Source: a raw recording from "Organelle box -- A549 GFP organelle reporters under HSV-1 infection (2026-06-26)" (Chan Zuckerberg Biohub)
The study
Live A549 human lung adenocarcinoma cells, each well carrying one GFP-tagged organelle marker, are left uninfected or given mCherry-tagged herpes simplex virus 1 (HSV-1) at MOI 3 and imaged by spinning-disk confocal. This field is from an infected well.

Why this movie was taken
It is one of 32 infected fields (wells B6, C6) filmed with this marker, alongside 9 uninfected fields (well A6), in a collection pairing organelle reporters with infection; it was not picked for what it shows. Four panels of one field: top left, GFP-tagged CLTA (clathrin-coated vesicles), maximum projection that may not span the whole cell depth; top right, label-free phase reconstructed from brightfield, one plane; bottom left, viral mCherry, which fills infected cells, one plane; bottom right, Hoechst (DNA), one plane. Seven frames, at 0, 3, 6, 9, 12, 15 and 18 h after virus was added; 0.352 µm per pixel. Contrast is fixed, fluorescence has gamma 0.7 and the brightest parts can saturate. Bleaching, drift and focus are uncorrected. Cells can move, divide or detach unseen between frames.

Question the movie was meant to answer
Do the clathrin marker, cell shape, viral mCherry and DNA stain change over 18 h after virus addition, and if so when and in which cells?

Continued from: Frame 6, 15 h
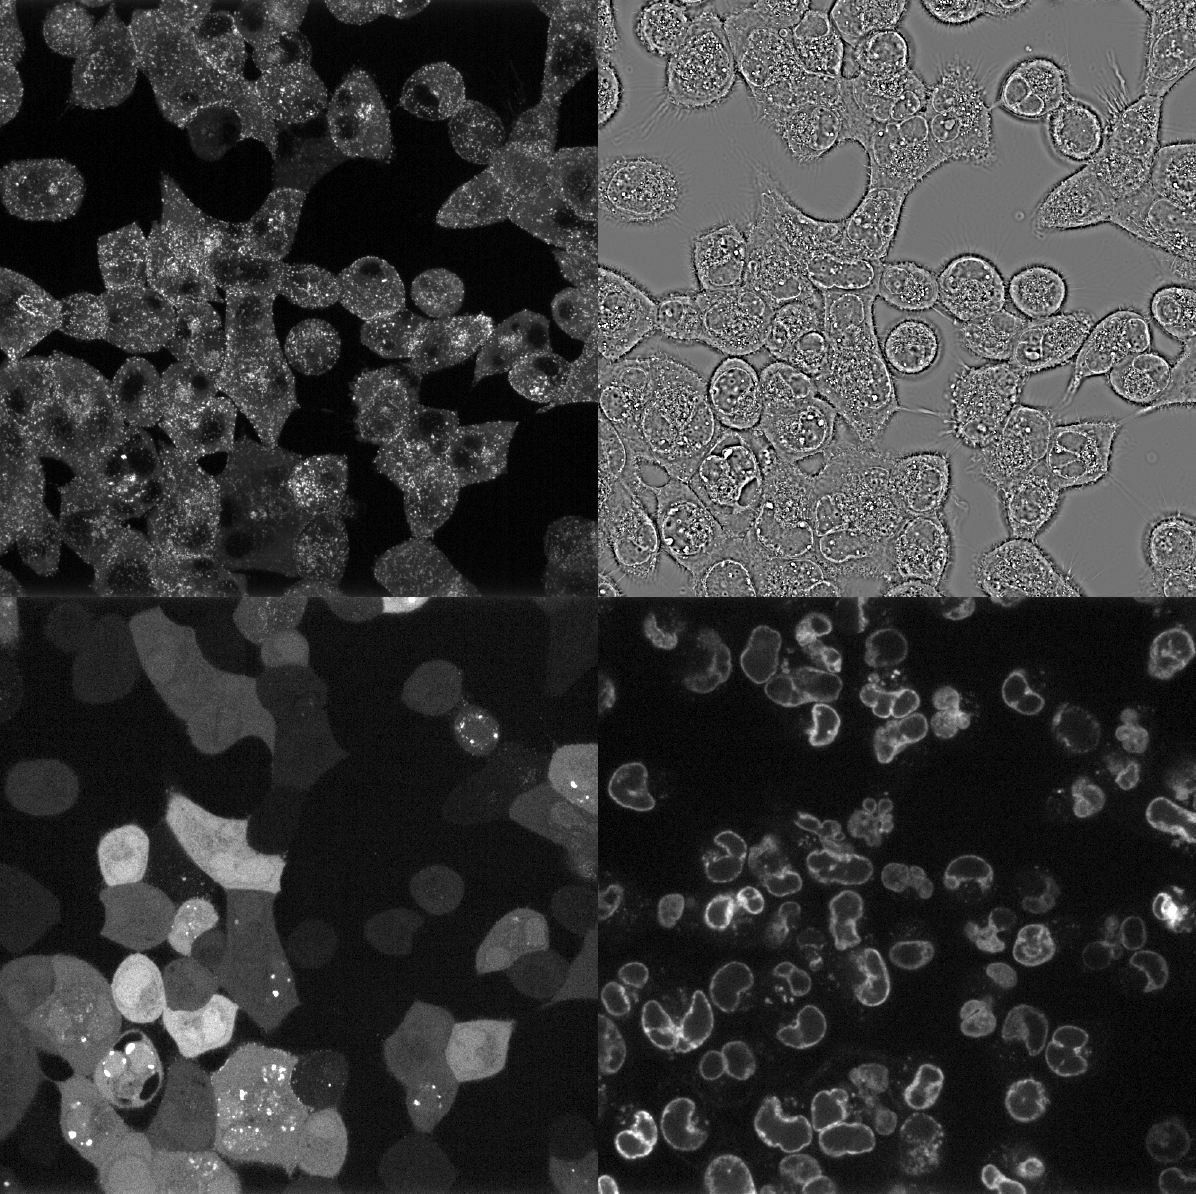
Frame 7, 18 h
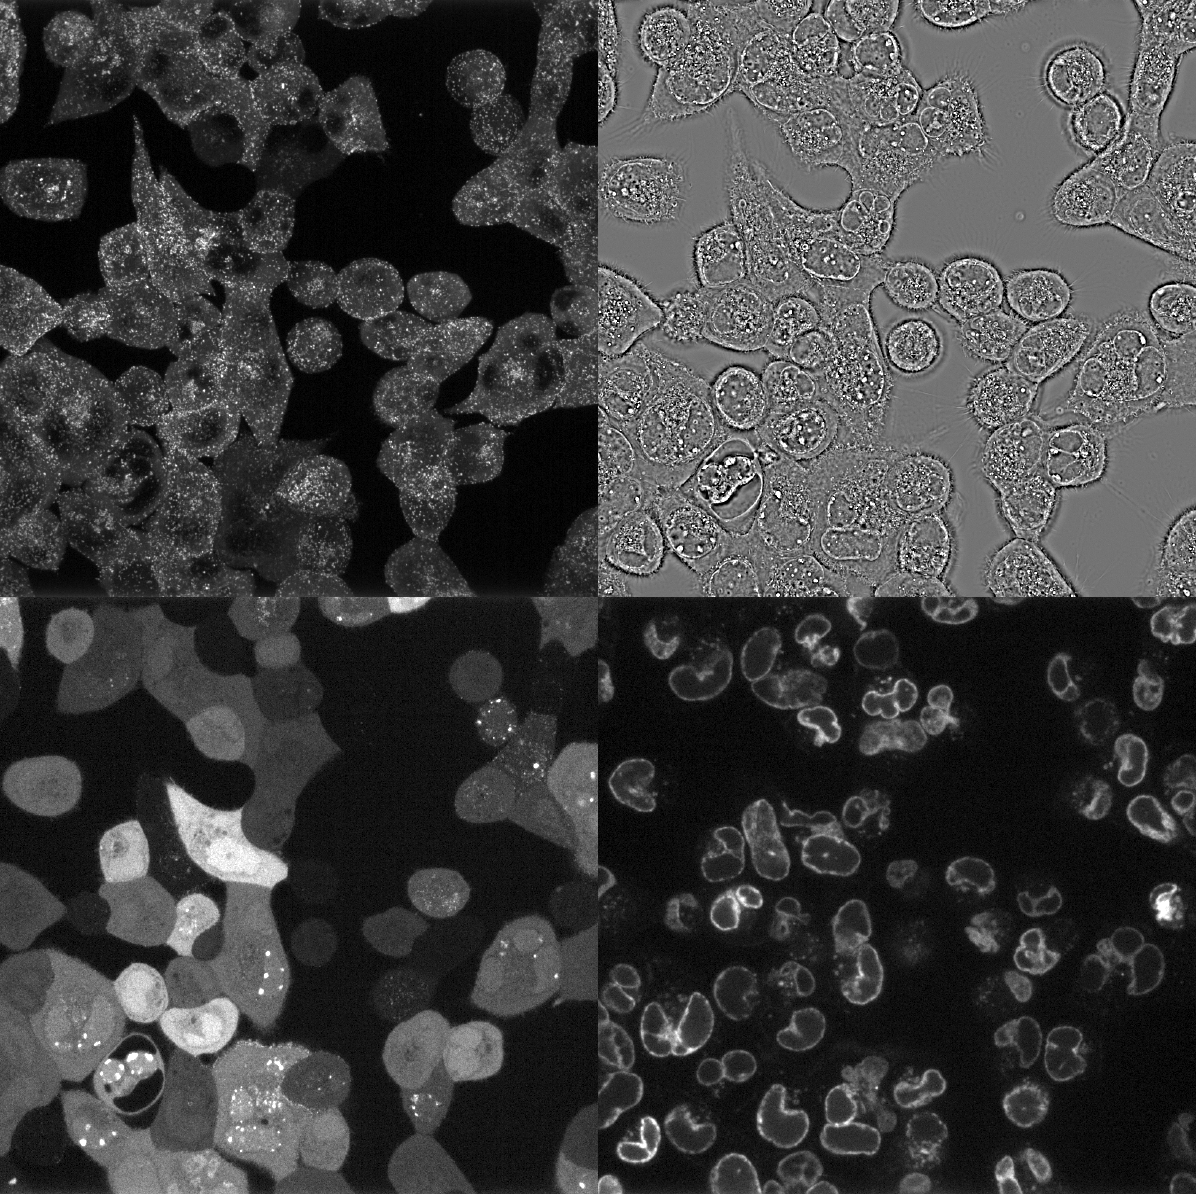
Infection is maturing without clearing the sheet: viral protein keeps building up, and most cells stay attached. The isolated left-edge cell and several upper-left cells gain mCherry, while in the brightest cells the nuclei now stand out above the cytoplasm, supporting nuclear accumulation. Almost every cell is now positive, over a very wide range. Two rounded cells near the centre are only dim, and another rounded cell beside them and a spread one above centre still show none. The nuclei of those two have not hollowed, so a few cells remain late or uninfected, and a cell can round without detectable reporter of its own.

The vacuolated lower-left cell has worsened. Its mCherry-rich contents have shrunk around two nuclear lobes, and fluid-filled space nearly surrounds them inside a thin rim. Vacuole fusion before death fits, as does a cell enclosed by a neighbour.

Right of centre, a bright cell and its dimmer neighbour have become one broad outline with no boundary in phase or CLTA-GFP, similar mCherry throughout and their nuclei gathered around one clathrin cluster. HSV-1-driven fusion is the likeliest reading, though overlap or respreading is not excluded.

Clathrin puncta persist. The left-edge cell's juxtanuclear cluster recovers somewhat from 15 h but stays smaller than before its mCherry appeared, with several large bright bodies beside it. That cell loosens its clathrin as reporter rises; others show no such trend.

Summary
HSV-1 uses A549 nuclei to express and copy its genome, and in other work it takes its final envelope from cytoplasmic membranes. Clathrin coats serve endocytosis and sorting near the Golgi and endosomes. At 0 h the sheet was confluent, without mCherry, and CLTA-GFP marked scattered puncta and juxtanuclear clusters. Cells began to draw apart by 3 h, before viral protein was detectable. By 6 h about eight cells showed faint mCherry, and by 9 h over a third did, as the sheet opened into clusters of contracted or rounded cells. Cover fell from about 99% to 66% by 12 h and then held. Expression reached about two thirds of nuclei at 12 h, nearly nine in ten at 15 h and almost all at 18 h, at very different levels. Bright mCherry puncta appeared in some cells, many of them inside rimmed nuclei in one large cell. Hoechst moved from filled nuclei to rims around dark interiors, first in a few cells at 6 h and widespread by 15 h, probably because replication compartments displaced host chromatin (PMC6832731). Clathrin puncta persisted throughout, while juxtanuclear clusters varied. Most cells remained attached at 18 h.

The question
Largely answered, except for clathrin. Viral mCherry clearly changes: absent at 0 and 3 h, faint in about a tenth of cells at 6 h, and in the majority from 12 h. DNA stain also changes: conspicuous hollow rims rise from none at 0 h to about a quarter of nuclei at 9 h and over 40% at 15 and 18 h, mostly in mCherry-positive cells. Two uninfected fields measured for this show none at any time; pre-existing lobed nuclei do not count. Cell shape changes from 3 h, strongly by 9 h. Many contracting cells were then mCherry-negative, but nearly all cells later became positive. Three uninfected fields instead spread, from 50-65% to 90-96% cover, and two other infected fields contract as here, so infection is the likely cause. The uninfected fields come from one well and started sparser, and the 3 h loosening alone is not distinctive. Clathrin loses its even spread as cells contract, yet puncta persist. The share of cells with a compact cluster is about the same at 0 and 18 h, after a brief rise at 3 h. No infection-specific clathrin change is established; that needs density-matched controls and volumetric imaging.

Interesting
1. Chromatin rims can precede clear mCherry. The isolated left-edge cell began a rim at 12 h with mCherry at background and had both a hollow nucleus and reporter at 15 h; two neighbours near the centre had hollow nuclei at 12 h with mCherry barely detectable. Replication may begin before the reporter accumulates. Moderately confident in the order, less in the cause. Test: stain ICP8 or label new viral DNA, with and without a viral polymerase inhibitor.

2. Right of centre, a bright cell and its dimmer neighbour at 15 h became one multinucleate outline at 18 h, with no boundary left and similar mCherry throughout. Two neighbours near the centre may have merged between 12 and 15 h. Viral glycoproteins may have fused them. Moderate confidence for the first pair, low for the second. Test: film every few minutes with a membrane dye, mix differently labelled cells, or block glycoprotein B.

3. A lower-left cell's mCherry-rich contents shrank inside a fluid-filled space between 15 and 18 h. The change is clear; whether it is vacuole fusion before death or a cell enclosed by its neighbour is not. Test: faster z-stacks with membrane, lysosome and death markers.

